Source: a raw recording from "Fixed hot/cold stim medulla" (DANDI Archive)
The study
The authors image live larval zebrafish by two-photon microscopy while the water flowing past is warmed and cooled, and ask how neurons of the medulla (hindbrain) represent hot and cold.

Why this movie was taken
It is one of many. Optical planes were recorded one after another, each with its own run of about the same 18 min temperature sequence; this is plane index 5 of fish 71 (6 days post fertilisation, nac -/-; Elavl3-H2B:GCaMP6s). It was not chosen for what it shows. The single grey panel is H2B:GCaMP6s: each small spot is a neuronal nucleus, brighter when its neuron is active. The field can include regions next to the medulla and may be rotated or mirrored. Approximate water temperature: near 25.7 °C at first; down to 22.4 (55-87 s); back to 25.8 by 120 s; 30.1 by 176 s; 33.2 by 232 s; slow drift, then cooling from 330 s to 23.0 at 433 s and 20.8 at 514 s; 24.8 by 556 s; 30.4 by 668 s, then about 31; cooling from 763 s to 21.7 at 947 s; 27.1 by 1022 s. There are 171 frames, each a 6.3 s average, so faster changes are blurred; 0.893 µm per pixel. Light smoothing, fixed contrast, no motion or bleaching correction; fine speckle is photon noise and focus can drift.

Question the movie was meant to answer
Does the activity of neurons in this plane change with water temperature, and if so, when and where?

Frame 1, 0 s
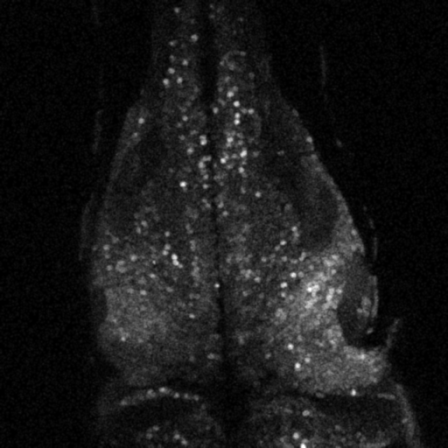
The medulla of a 6-day larval zebrafish is resting in water near 25.7 °C, with scattered neurons standing out from a dim majority. It forms two halves either side of the dark midline, narrowing toward what is probably the spinal cord. At the opposite, broad end, denser cell fields that are probably cerebellar lie next to what looks like the tectal border. The dark lateral zones are probably neuropil, where axons and dendrites meet and few nuclei carry the reporter.

In other work on larval zebrafish, trigeminal and other somatosensory neurons detect temperature and pass it to hindbrain circuits, which transform it into signals for absolute temperature or its change and adjust swimming. Firing admits calcium, which spreads into the nucleus and brightens H2B:GCaMP6s, with a decay over seconds. The coming cooling and warming can therefore reveal cells tuned to cold, heat or the direction of change.

Bright nuclei now lie in paired groups beside the midline caudally and scattered farther rostrally, with a brighter lateral cluster on one side. One frame cannot separate firing from high reporter expression, and the asymmetry may simply reflect a tilted plane. This is a baseline, and no thermal response can be claimed yet.

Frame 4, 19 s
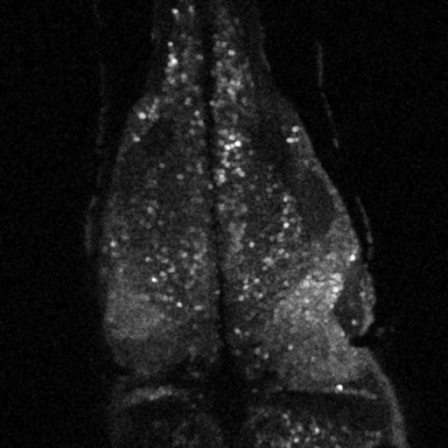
The medulla has not yet been given a temperature change, since the water is still near 25.7 °C, so the new pattern of bright neurons cannot be a thermal response. Most of the turnover probably comes from tissue moving through the focal plane: the brain outline, the lateral notch and the probable tectal border change along with the nuclei, and firing cannot reshape anatomy.

The shift is largest early. By 13 s, a medial cluster in the caudal medulla and a lateral column of nuclei on the same side can be matched to those at 19 s, so the same neurons are probably now being sampled. A few nuclei at that side's caudolateral edge stand out more in the last frame, which may be spontaneous firing or residual drift.

The first frame is therefore a poor baseline, contrary to my earlier note; cooling responses should be judged against the steadier period just before 55 s, if the plane holds.

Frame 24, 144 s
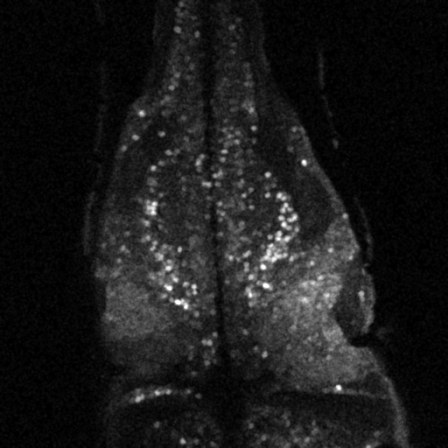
Neurons here respond first to cooling, and other neurons fire briefly before any heating. By 63 s, as the water begins to cool, individual nuclei brighten in the dense rostrolateral field, probably cerebellar or bordering it. By 82-88 s many are bright there on one side and fewer on the other. Brightening also spreads among rostral medullary nuclei. By 101 s these signals have largely faded, while tectal and medullary landmarks still match those at 69 s, so drift is an unlikely explanation. The water at 101 s, near 24 °C, was colder than at 63 s but rewarming, suggesting sensitivity to falling temperature rather than cold itself; adaptation is also possible.

Between 107 and 113 s the sampled nuclei change, indicating a focal shift just after rewarming begins. Then long bilateral bands of nuclei bordering the lateral neuropil brighten strongly at 144 s, converging toward the midline rostrally. Their landmarks stay matched to 119 s, so this is firing. The water, however, has been steady near 26 °C since about 120 s and the next warming step is only just due, so heat is not yet the cause. The nuclei smear at 138 s, so the fish or tissue moved just before; recruitment with a swim or arousal is the likelier explanation.

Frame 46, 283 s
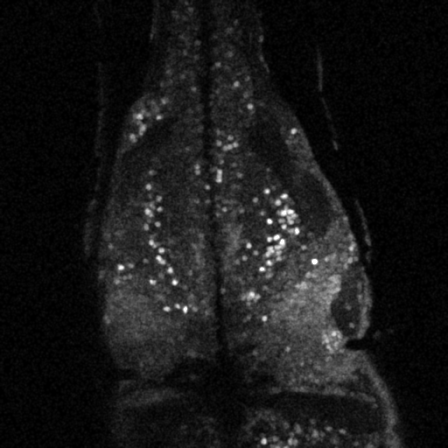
Heat probably keeps the lateral medullary neurons active, most convincingly on the notch side. As the water warms from 26 to 30 °C (148-176 s) and is then held there, the bands stay moderately bright but flicker from one frame to the next, dimming at 170 s and again at about 207 s, when slight blurring probably contributes. They brighten sharply on both sides at 214 s, as the water climbs again from 30 toward 33 °C. Part of the swing is focal, because the paramedian caudal nuclei change too. Even so, many notch-side band nuclei are brighter at 258 s, about 33 °C, than at 170 s, about 30 °C, while a compact cluster in the opposite band barely changes. The notch-side nuclei stay bright at 283 s, after warming has ended and the water is slowly cooling, which suggests a sustained heat signal or heat-driven motor activity rather than pure sensitivity to warming.

Scattered nuclei in the probable cerebellar field brighten through the second ramp, peak at 239 s just after it ends, and mostly fade by 258 s, perhaps a brief response or spontaneous firing.

Between about 245 and 283 s the tectal-border nuclei go and caudolateral nuclei come to stand out, so the plane slides gradually to another depth while the water stays hot.

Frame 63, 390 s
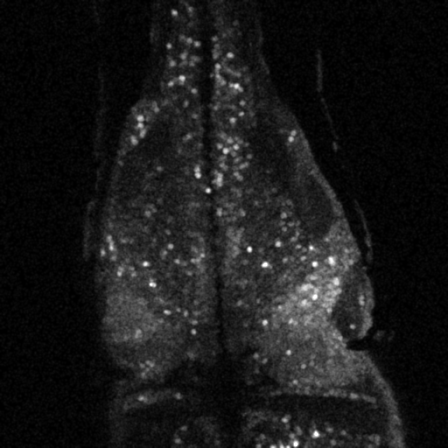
Cooling is switching off the heat-active lateral neurons and recruiting a different population. Both bands stay bright through 320 s, as expected of a sustained heat-related signal. Nuclei smear at 339 s, so the fish or tissue moved just after cooling began. The bands then dim while keeping their recognisable pattern: about two-thirds of the notch-side nuclei bright at 302 s are still bright at 346-358 s, near 30 °C, and under a third by 371 s. Water was still about 28 °C, so absolute heat alone may not explain the band's activity; falling temperature may suppress it, or reduced motor drive may contribute.

As the bands fade, paramedian and caudal medullary nuclei brighten on both sides. A few are already active before cooling, more join from about 340 s, and most are bright by 377-390 s. The notch-side rostrolateral field, probably cerebellar, only begins to join at 383-390 s, as in the first cooling. Its return while water is near 27 °C, above the starting temperature, strengthens the case for sensitivity to falling temperature.

The nuclear cluster beside the notch disappears after the movement, suggesting a focal shift, but persistent paramedian and caudolateral landmarks make drift alone unlikely.

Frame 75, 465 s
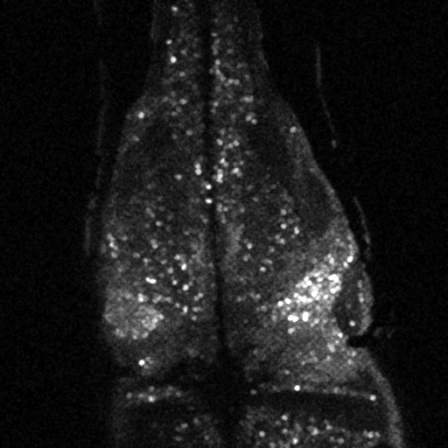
Cooling has recruited the dense rostrolateral fields on both sides, and their activity now looks sustained. Many notch-side nuclei brighten from 402 s, become intense by 415-427 s and stay bright at 465 s; the opposite field joins more weakly, at about 427-440 s. Outlines and many individual nuclei stay matched, so firing explains this better than drift. If these are cerebellar granule cells, as their packing suggests, they are probably receiving mossy-fibre input carrying thermal or motor signals. The side-to-side delay may reflect different thresholds or a tilted plane sampling different cells.

After 433 s cooling slows several-fold, yet the fields do not dim. This qualifies my earlier emphasis on falling temperature: they probably also carry a cold signal, although slow cooling continues.

The caudolateral cluster opposite the notch fades steadily over this interval, a more transient response consistent with rapid cooling or adaptation. Most caudal paramedian nuclei stay active through 465 s, although individual cells drop out and others join. A few rostral medullary nuclei opposite the notch brighten only at 465 s, too recently to assign to cold.

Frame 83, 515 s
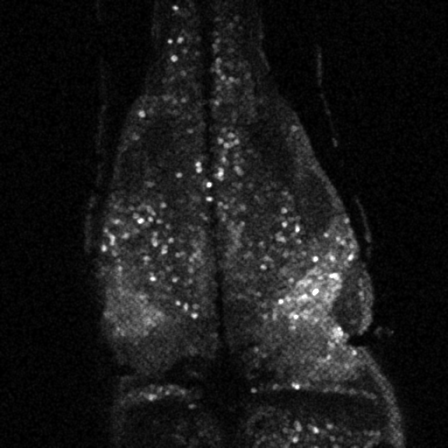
The rostrolateral field beside the notch stays active as the water creeps to its coldest point, about 20.8 °C, and loses strength mainly at the end. Some of its most intense nuclei dim from about 484 s and the opposite field steps down at the same time, but most of the notch-side field remains bright through 509 s. It then weakens at 515 s, just as rewarming begins, while tectal and medullary landmarks still match. A signal held for more than 90 s in cold, slowly cooling water fits sustained sensitivity to cold with partial adaptation; it is less easily explained by cooling rate alone.

Other neurons are active only briefly. Nuclei at the rostral edge of the notch-side field flare around 484-496 s and fade by 509 s, and a few nearby medullary cells peak around 490-496 s. The rostral medullary nuclei that brightened at 465 s have eased too.

At 515 s lateral medullary nuclei opposite the notch brighten abruptly, in the region of the earlier heat-active band. The plane is nearly steady, so this is probably firing; early rewarming, extreme cold or motor activity could each drive it.

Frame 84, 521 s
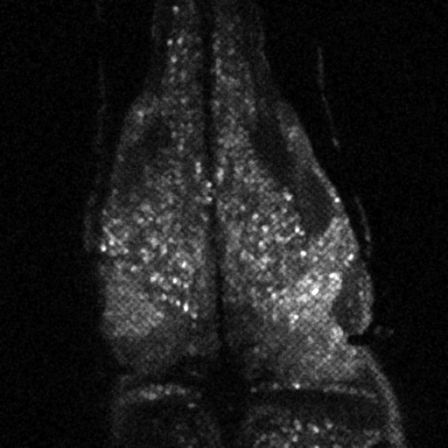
Neurons across the medulla are beginning to fire together as rewarming starts. Within one frame moderately bright nuclei appear on both sides, and the rostral and middle medulla brighten overall while the probable cerebellar region and tectum do not. The tectal border, the notch and the notch-side rostrolateral nuclei stay matched to earlier frames, so the plane has moved little. The lateral neuropil gains sharper borders because active cells now surround a zone that holds few labelled nuclei and stays dark.

The water has only warmed from 20.8 to about 21.5 °C, far too cold for an absolute heat signal. Sensitivity to the start of warming is possible, but recruitment this broad could equally be a swim or arousal, perhaps triggered by the change; the tail was not recorded. Some caudal paramedian nuclei dim and the notch-side rostrolateral field weakens further at the same time, as expected if their cold-related drive is being withdrawn.

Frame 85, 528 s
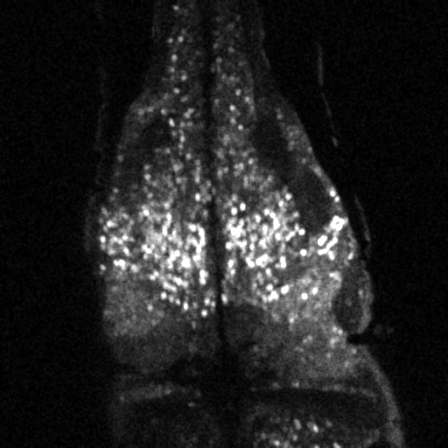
Neurons throughout the rostral medulla fire strongly and almost together on both sides as the water rewarms. Within one frame, dozens of nuclei brighten from beside the midline out to the lateral neuropil, with a compact cluster at that neuropil's edge on the notch side, while caudal nuclei gain more modestly. The neuropil borders, notch and several tectal nuclei stay matched, and nuclei at the neuropil's corner brighten in place, so firing explains most of this. Some midline nuclei are lost, so a small focal change remains possible.

The water is only about 22 °C, well below the starting temperature, so these cells are not signalling absolute heat. Sensitivity to rising temperature fits, but such synchronous recruitment could equally reflect a swim or arousal triggered by warming.

The notch-side rostrolateral field dims meanwhile, consistent with loss of its cooling-related drive, though focus may contribute.

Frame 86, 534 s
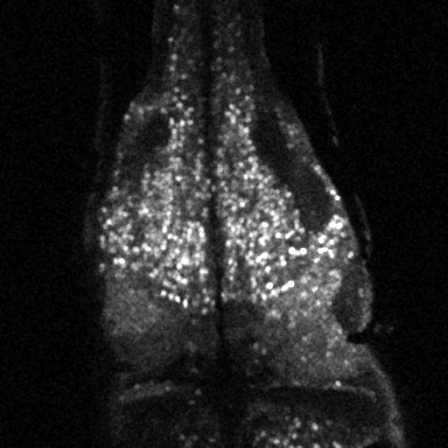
The medullary burst is as strong as at 528 s and is spreading caudally as the water warms to about 22.7 °C. The rostral medulla has eased slightly, its intense paramedian clusters breaking into separate bright nuclei, while the middle and caudal medulla brighten further and fill both halves, especially along the medial neuropil borders. Nuclei in the most rostral rows on both sides and at the notch-side neuropil edge can still be matched and remain bright. A rostral peak followed by caudal recruitment suggests activity passing along the medulla, as descending motor or arousal drive might, rather than a simple readout of a steady warming rate; at 6 s per frame the true sequence cannot be resolved.

The neuropil opposite the notch gains a sharper edge because the cells around it are now active. The tissue slides by a few micrometres and some midline nuclei disappear, so a small focal contribution is possible, but tectal landmarks still match those before the burst.

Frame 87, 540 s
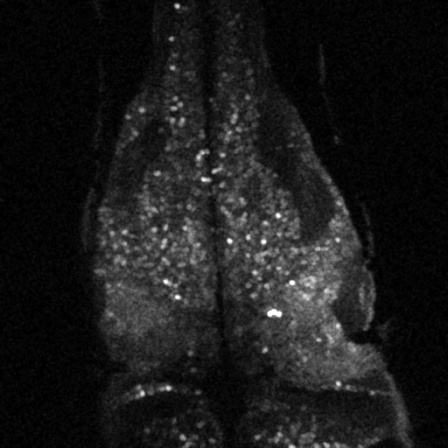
The synchronous burst is collapsing, and the plane shifts depth in the same step. Most rostral and band nuclei dim together on both sides, and the middle medulla loses nearly all its added brightness. Nuclear calcium can fall substantially within 6 s once firing stops, so a brief swim- or arousal-linked burst explains much of this. At the same time the tectal-border nuclei change, the caudolateral contour opposite the notch is redrawn, and a compact ring of caudal midline nuclei appears. That arrangement is not the one seen just before the burst; it resembles the depth sampled at 113-126 s, after the first rewarming. The loss of individual nuclei therefore cannot all be read as silencing.

The water is still warming, near 23.3 °C, so a pure warming-rate signal should not have ended. A few rostral nuclei, apparently matched on the notch side, remain bright. A tight cluster at the rostral medullary edge on that side is newly intense, either firing or newly in focus.

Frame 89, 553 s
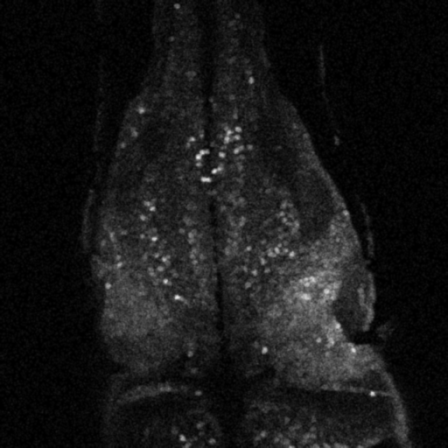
Medullary activity is falling back broadly although the water is still warming, from about 23.3 to 24.5 °C, so these neurons are not simply reporting warming rate. Most scattered nuclei on both sides have dimmed strongly by 547 s, then more slowly to 553 s. The caudal midline ring stays in register throughout, and tectal landmarks hold too, suggesting that much of this is real calcium decay after a brief swim- or arousal-linked burst. The tight cluster at the notch-side rostral edge also fades in place over about 13 s, beside a nucleus that persists, which favours a burst of firing over focus.

A sparser, roughly paired set of nuclei remains active in lateral rows on both sides, perhaps carrying a longer warming signal. Caudal paramedian nuclei beside the ring stand out more, mainly on the notch side, through either recruitment or focus. The rostrolateral field beside the notch, intense in the cold, is now back to a dull level with only a few brighter cells, as expected if cold or cooling drove it.

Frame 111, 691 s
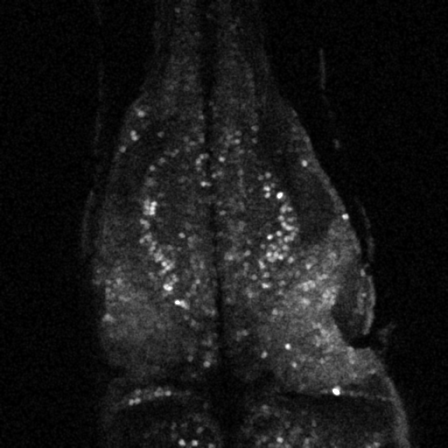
The lateral medullary neurons switch on as the water is heated again, in bands on both sides. From 553 to 634 s, while the water creeps from about 24.5 to 26 °C, they stay weak. Fast warming then resumes at about 640 s. A few nuclei brighten at 641-647 s, near 27 °C, and from 660 to 666 s, near 30 °C, dozens are intense along both neuropil borders. Because temperature and warming rate rise together, the onset cannot separate a heat threshold from a response to warming. Most nuclei remain bright at 691 s, when the temperature has levelled near 31 °C, so the activity outlasts the ramp, as in the first heating. A sustained heat signal or heat-driven swimming would fit. Nuclei smear at 653 and 685 s, so the fish or tissue moved during this period.

Many notch-side band nuclei brighten in place beside a stable neuropil border, so firing explains most of the rise; new tectal-border and caudolateral nuclei suggest a minor focal change. During the earlier cooling the notch-side band was already nearly silent at about 28 °C, a temperature at which it is now coming on, so its drive may depend on the direction of change.

Caudal paramedian nuclei, bright until about 622 s, fade by 666 s, perhaps inhibited by heat, though the ring dims too, so focus may contribute.

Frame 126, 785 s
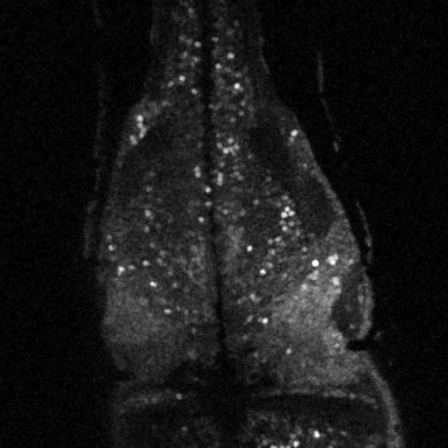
Cooling is again shutting down the heat-active lateral neurons while caudal neurons come on. During the plateau near 31 °C both bands dim at 704 s, although the caudal midline ring holds its place, and both are intense again by 710-716 s. The notch-side band then stays strong while the opposite one slowly weakens. Since temperature barely changes, heat probably sustains this activity while swimming or arousal modulates it, though small focal changes may contribute.

The notch-side band is still strong at 766 s, but by 785 s, near 29.5 °C, it has weakened to a smaller group of bright nuclei and the opposite band is nearly silent. Meanwhile nuclei toward the spinal cord brighten on both sides, faintly by 766 s and clearly by 779-785 s, and the caudolateral cluster opposite the notch intensifies. Water this warm cannot be signalling cold, so these cells probably respond to falling temperature, as in the earlier cooling.

Changes at the tectal border and notch show the plane also shifted, between about 760 and 785 s, so drift probably exaggerates both the loss and the gain. It is unlikely to create the gain, because most of these caudal nuclei were dim in hot water at 283-302 s, when the plane lay at a similar depth.

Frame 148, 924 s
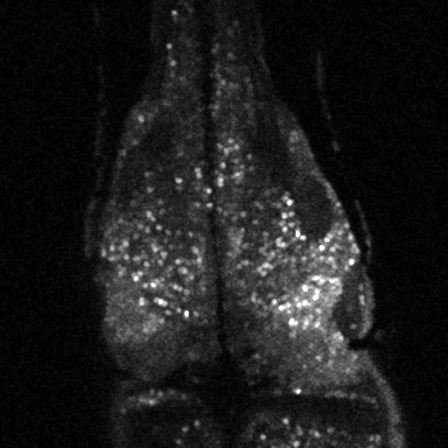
Two neuronal populations take turns as the water cools from about 29 to 23 °C. Nuclei toward the spinal cord stay active on both sides through the end of the first fast cooling and the slow drift near 26-27 °C that follows. They then go quiet abruptly: most are still bright at 880 s, but few at 892 s, just as fast cooling resumes. A small focal change accompanies this, yet a loss of most of them within about 12 s suggests real silencing. They may be active only at falling, intermediate temperatures, or be inhibited by stronger cooling.

The dense notch-side rostrolateral field stays weak until the same moment, begins brightening at 886-892 s, near 25 °C, and has dozens of intense nuclei by 917-924 s. The midline ring keeps its place, so firing explains most of this. In the two previous coolings the field also came on at about 25-26 °C, and during the second it stayed active in nearly steady cold. A cold threshold therefore fits, although each onset coincides with fast cooling. At 924 s rostral medullary nuclei opposite the notch join abruptly and in large numbers, which looks more like a shared drive than a threshold.

The notch-side band, weak at 829-854 s, revives by 892 s near 25 °C. If these are the heat-active cells, they probably respond to both extremes or to swimming and arousal.

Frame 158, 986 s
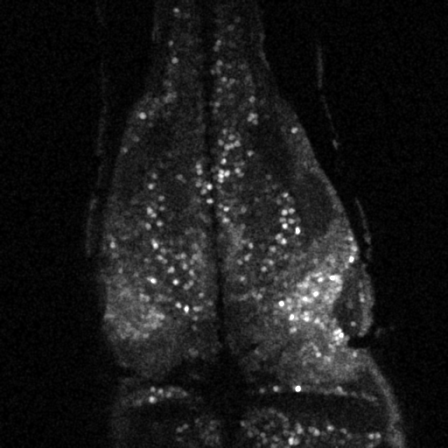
Cold keeps the rostrolateral field active, while synchronous bursts come and go across the medulla. At 930 s rostral and middle medullary neurons brighten together on both sides, the strongest such event since 528-534 s, although the water is still cooling, near 22.5 °C. Tectal and midline landmarks match, so this is firing. It fades by 936-942 s, faster than any temperature change, which points to swimming or arousal. Since the earlier burst came during rewarming, bursts of this kind are not tied to one direction of change.

The water then stays near 21.3 °C. The notch-side rostrolateral field remains active throughout, easing at 949-961 s. Medullary nuclei medial to the notch-side band brighten at 955 s, ease, and brighten again at 974 s, when the rostrolateral fields on both sides surge with them; this eases by 986 s, near 21 °C. Temperature is almost flat, so the surges are again probably swim- or arousal-linked, superimposed on a sustained cold signal.

The notch-side band persists throughout in this cold water, so it does not report heat alone.

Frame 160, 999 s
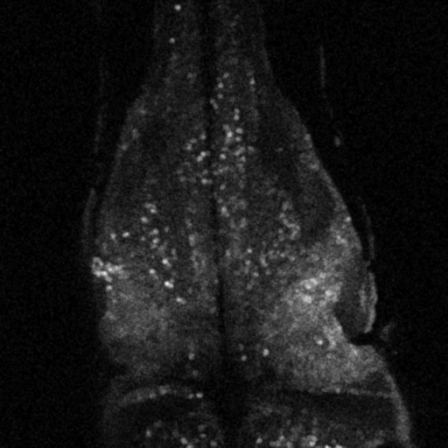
The rostrolateral neurons beside the notch are quieting at the turn from cold to rewarming. The water is at its minimum, about 20.9 °C, until roughly 991 s. Between 986 and 993 s many of the field's intense nuclei fade, while the lateral neuropil, tectal border and notch-side band stay in register. This continues the decline after the 974 s surge and coincides with the start of fast warming, as when the field collapsed at the previous rewarming, so loss of cold-related drive is a good explanation. Rostral medullary nuclei opposite ease more modestly, and the notch-side band keeps most of its members, so its activity outlasts the field's.

By 999 s, near 23 °C, the medulla has moved relative to the focal plane, so the band's sudden dimming cannot be read as silencing. The midline groups are rearranged, the tectal nuclei are replaced, and the tissue beside the notch changes form. A compact bright cluster at the lateral edge opposite the notch appears in the same step; a similar cluster showed at 157 and 609 s, so it is newly sampled tissue rather than newly firing neurons. The plane went to much the same depth after rewarming at 107-113 s and at 540 s. The temperature step or its water flow probably displaces the tissue, although a swim could do so too.

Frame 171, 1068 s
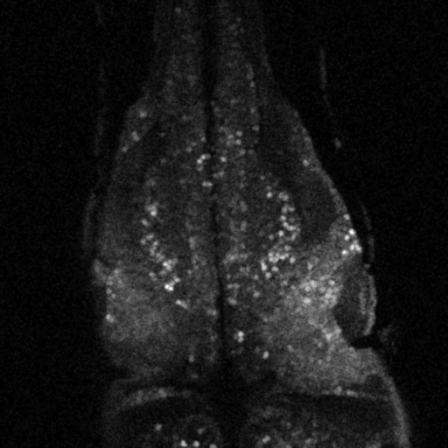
Lateral medullary neurons on both sides are active again as the water returns to about 27 °C. At 1005-1011 s, near 25 °C, both bands are weak, but by 1018 s, near 26.5 °C, many of their nuclei brighten and at 1030 s they are intense. That peak is partly focal, because caudal midline groups and tectal-border nuclei change too. Yet the bands remain visible at 1055 and 1068 s, weaker than at the peak, and midline landmarks at 1055 s resemble those at 1011 s, so firing explains much of the gain.

During the previous fast warming the bands also came on at about 27 °C, so the two onsets agree on either a warm threshold or a response to rapid warming. Partial persistence after the water levels off argues against a simple rate signal. Nuclei smear at 1043 s and the bands brighten again at 1050 s, so swimming or arousal probably modulates them.

The rostrolateral field stays dull throughout, as expected away from cold. The compact lateral cluster opposite the notch fades by 1024 s, so focus or its own activity is still changing. A lateral group just caudal to the notch glows briefly at 1005 s and returns at 1068 s, too intermittently to tell firing from focus.

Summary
In other work on larval zebrafish, somatosensory neurons detect water temperature and hindbrain circuits transform that signal and adjust swimming. In this movie, several medullary and neighbouring populations take turns. Lateral medullary bands on both sides are active in hot water, through about 320 s and again from 660 s to about 766 s. They weaken early in each cooling, by 371 s and, on one side more than the other, by 785 s, while paramedian neurons toward the spinal cord come on. The dense rostrolateral fields, probably cerebellar, join at 63-88 s, 396-509 s and about 890-986 s, each time in cooling or cold water, and fade at rewarming. Broad bursts cross the medulla on both sides at 521-534 s, as rewarming begins from 20.8 °C, and more weakly at 930 s while the water is still cooling. The tectum kept its landmarks through 534 s, so the first burst is firing; the plane changed depth only at 540 s. The bands return at 1018-1068 s.

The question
Partly. Activity changes with temperature, in place and more than once. The most consistent response is in the notch-side rostrolateral field, which comes on at about 25-26 °C in all three coolings, stays active in nearly steady cold and stops when warming starts; recordings of two neighbouring planes of this fish show the same. Caudal paramedian neurons are active in both long coolings although the water is still warm (390 and 785 s, about 27 and 29.5 °C, similar landmarks). Heat-related activity lies in the lateral bands (283, 666-691, 1068 s). The plane itself moves with temperature: it switches to a similar depth after each rewarming (107-113, 540, 999 s) and moves back in the heat or at the start of cooling (about 245-283 and 760-785 s), so comparisons across those steps are unsafe. Absolute temperature, rate, adaptation and swimming cannot be separated in one fish without tail recording.

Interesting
1. The lateral bands are not simple heat cells. They come on at about 27 °C in both later warmings (641-660 and 1018-1030 s), yet the notch-side band is nearly silent at 28 °C during cooling (371 s), and some of its cells fire in the cold (892-986 s). Several surges follow frames smeared by movement (138, 653, 1043 s). They may combine temperature with its direction or with swimming. Moderately sure; test with randomised steps to the same temperature and tail recording.

2. The 521-534 s burst stops sharply at the probable cerebellar field and peaks rostrally before caudally. It is probably a shared motor or arousal drive rather than a response to rewarming: a weaker event occurs during cooling at 930 s, and a neighbouring plane of this fish shows similar bursts near 25 °C at 119-125 s and during cooling at 924 s. Sure of the firing, fairly sure it is not specific to warming; test with tail recording, with and without paralysis, using faster volumetric imaging.

3. The notch-side rostrolateral field responds sooner and more strongly than its opposite (390-440 s). This could be lateralised input, but a tilted plane is likelier. Low confidence; test with whole-volume imaging, several fish and a granule-cell marker.

